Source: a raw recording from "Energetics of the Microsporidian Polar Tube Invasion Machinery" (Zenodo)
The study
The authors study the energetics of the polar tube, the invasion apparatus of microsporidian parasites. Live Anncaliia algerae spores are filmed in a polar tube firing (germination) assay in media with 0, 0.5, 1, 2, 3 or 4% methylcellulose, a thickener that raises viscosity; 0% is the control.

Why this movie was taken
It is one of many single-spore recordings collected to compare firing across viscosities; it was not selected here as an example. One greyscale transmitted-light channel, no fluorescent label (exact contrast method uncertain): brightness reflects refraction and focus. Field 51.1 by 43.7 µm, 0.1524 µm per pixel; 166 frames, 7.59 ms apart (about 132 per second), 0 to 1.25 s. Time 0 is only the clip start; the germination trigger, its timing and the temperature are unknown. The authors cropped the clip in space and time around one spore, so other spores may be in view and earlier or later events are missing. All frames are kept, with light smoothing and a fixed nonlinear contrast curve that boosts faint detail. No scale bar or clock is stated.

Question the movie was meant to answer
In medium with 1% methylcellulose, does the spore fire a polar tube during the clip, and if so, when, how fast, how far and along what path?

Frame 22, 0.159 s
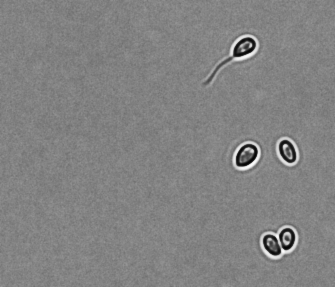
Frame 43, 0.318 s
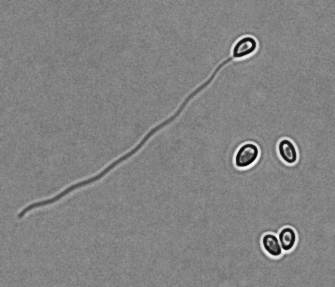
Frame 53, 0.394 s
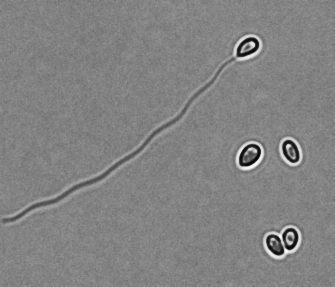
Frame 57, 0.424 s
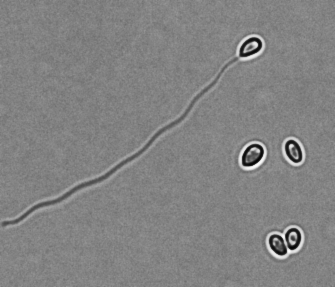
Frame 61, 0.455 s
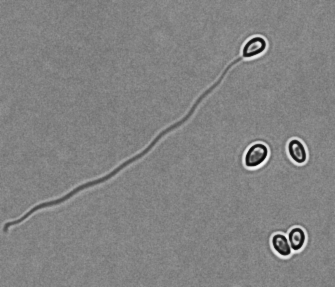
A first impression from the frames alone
A paler stretch leaves the spore and travels along tube already laid down while tip extension is slowing. The notes track a paler stretch a few micrometres long from about 4 to 15 µm along the tube between 0.28 and 0.34 s, at roughly 180 µm/s. The tip has by then slowed to about 100 µm/s or less. The tube around it keeps its place, so something inside the tube may be flowing faster than the tip extends. It could be a gap between cargo packets, thinner fluid entering behind dense cargo, or the trailing edge of a dense packet. If the tube is sealed at the tip and its width is constant, internal flow faster than tip advance needs cargo compaction, leakage, widening or unfolding of inner tube layers. A brief tilt of the tube is the main rival. The movement is fairly secure; its cause is not.

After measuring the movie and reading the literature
A pale stretch outruns a spore tube's tip
In one microsporidian spore, while the firing tube was slowing down, a paler stretch about 6 µm long left the spore and slid along tube already in place at about twice the apparent speed of the growing tip, so something inside was moving; what it was, and why it was faster, is untested.

Not tested, and needed for the cause: a label on the pale material, tip length in three dimensions, and a testable 0% control.

A microsporidian spore infects by shooting out a thin tube, thought to turn inside out like a glove finger, and sending its contents through it. In this film something moves inside the tube while it is still growing. By frame 37 the tip is 37 µm out and slowing. A paler stretch, mostly 5-8 µm long, leaves the spore and moves along tube already in place, reaching about 18 µm by frame 50. It scores about four times higher than any later stretch of film and the stage hardly moved meanwhile. The tube behind stays paler and the spore's interior brightens while a neighbour's does not, consistent with the spore emptying into the tube. No other spore of the five opened shows so strong a band.

The first reader inferred that content outruns the tip and that this needs compaction, leakage, widening or unfolding of inner layers. The first half holds in this spore. For the second, eversion itself predicts that inner tube not yet turned out moves at twice the tip speed. The ratio here is 1.86-1.92. An alignment method gives 2.25-2.5 in four windows, but 5.75 late. In 1% spore 5 it gives 2.0 in one window of four and 1.5, 1.5 and 4.25 in the others. In 2% spore 2 the weak streak runs near tip speed. So a ratio near two is clear in 1 of 3 spores compared.

Could processing produce it? Projection can: the tip later leaves the focal plane, so its speed is underestimated and ratios rise; some bias may exist already in frames 37-46. The baseline averages frames before and after, which affects amplitude more than position. The fixed contrast curve cannot make a band travel. Streaks after frame 50 occur while the stage moves about 0.5-1 px per frame (roughly 10-22 µm/s). After drift correction, fixed camera pattern would move toward the tube's tip at such speeds. That is too slow for streaks at 50-80 µm/s in frames 48-58, but it could contribute after about frame 60. In spore 5 the same artefact would move the other way.

The identity of the pale stretch is open. Timing resembles labelled nuclei in this species (PMC7526891), but it slows at 37% of the tube, whereas a review puts the nuclear pause at about three-quarters. A dilute or vesicle-rich stretch is equally possible; dense and lucent tubes are known in a relative. It leaves at 73% extension, late for the tail of the inner tube.

Cargo movement in the tube is known. What is left as new is one label-free case with its speed measured against the tip. A movie of labelled nuclei with fast transmitted light, in tubes lying in one focal plane, would decide.

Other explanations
1. The band is the paired nuclei. For: published labelled nuclei have aspect ratio 0.11 in the tube, enter at about 500 ms when 90% extension averages 830 ms (60%), approach 270 µm/s and pause inside; here the band enters at about 59% of the interval to 90% of final projected length and slows near 18 µm. Against: no label; 59% uses single-frame timings; more streaks follow; a review places the pause about three-quarters along, whereas 18 of 49.6 µm is 37%. About 25%, compatible with the main explanation.
2. The band is the trailing end of the uneverted tube. For: ratio near 2. Against: it should leave at 50% extension; here 36 of 49.6 µm (73%), and the fit needs 67-75 µm total. About 12%.
3. Full-bore plug flow in a sealed tube of constant bore predicts 1. Contradicted here unless tip speed is underestimated nearly twofold by projection, or the tube widens, leaks or contents compact. About 20%.
4. Viscous flow fastest on the axis gives up to 2 times the mean. The band lengthens as it fades, so spreading is not excluded. About 15%.
5. Tilt, defocus or a bending wave. Against: width constant and lateral shift broad. For: both core and halo lose contrast, as defocus could cause, and 0.5% spore 8 shows tube-wide simultaneous darkness changes. About 8%.
6. Stage drift or splicing for the band: under 2%. For the streaks after about frame 60 it is not excluded (see full report).

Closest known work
Nearest: PMC7526891 (opened, passages): same species; labelled nuclei enter before full extension, approach 270 µm/s ('comparable to PT extension'), stretch and pause; it proposes that eversion lets cargo enter after 50% extension. Same: cargo moving in laid-down tube during late extension. Left as new: a label-free moving band at 7.6 ms per frame, with its speed compared with the tip's in the same tube.
PMC10942582 (opened, passages): eversion models with a sliding inner tube; no measured inner speed in passages read.
PMC10931468 (opened, passages): Vairimorpha; dense-cargo and electron-lucent tubes by cryo-tomography, a static counterpart to dark and pale stretches.
PMC10865828 (opened, passages): Nosema; vesicles and nuclei pass through the tube.
PMC10381864, PMC10468886 (reviews, opened, passages): sporoplasm transport from 50% extension; tube-within-tube.
Not available: Weidner 1982, 1994, 1995. Not opened: PMC7805729 (everting robots).

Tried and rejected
Stage drift and splicing as cause of the band. Lateral shift and width. Noise, by later windows and reversed direction. End of the inner tube as the band, by the 50% rule. Repeats in 0.5% spore 8 and 2% spore 2: weak, mixed with the dark phase just behind the tip. In 1% spore 5, frames 50-52 score nearly equally in both directions (5.7 and 5.65; 5.1 and 5.0), so that patch is not evidence of movement; forward exceeds reverse later (4.4 against 3.3 at frame 54, 2.5 against 1.3 at 68). A diagonal in 1% spore 8 overlaps tube displacement and reverse scores equal or exceed forward ones; not counted. Ratios after about frame 60: projected tip length nearly flat.

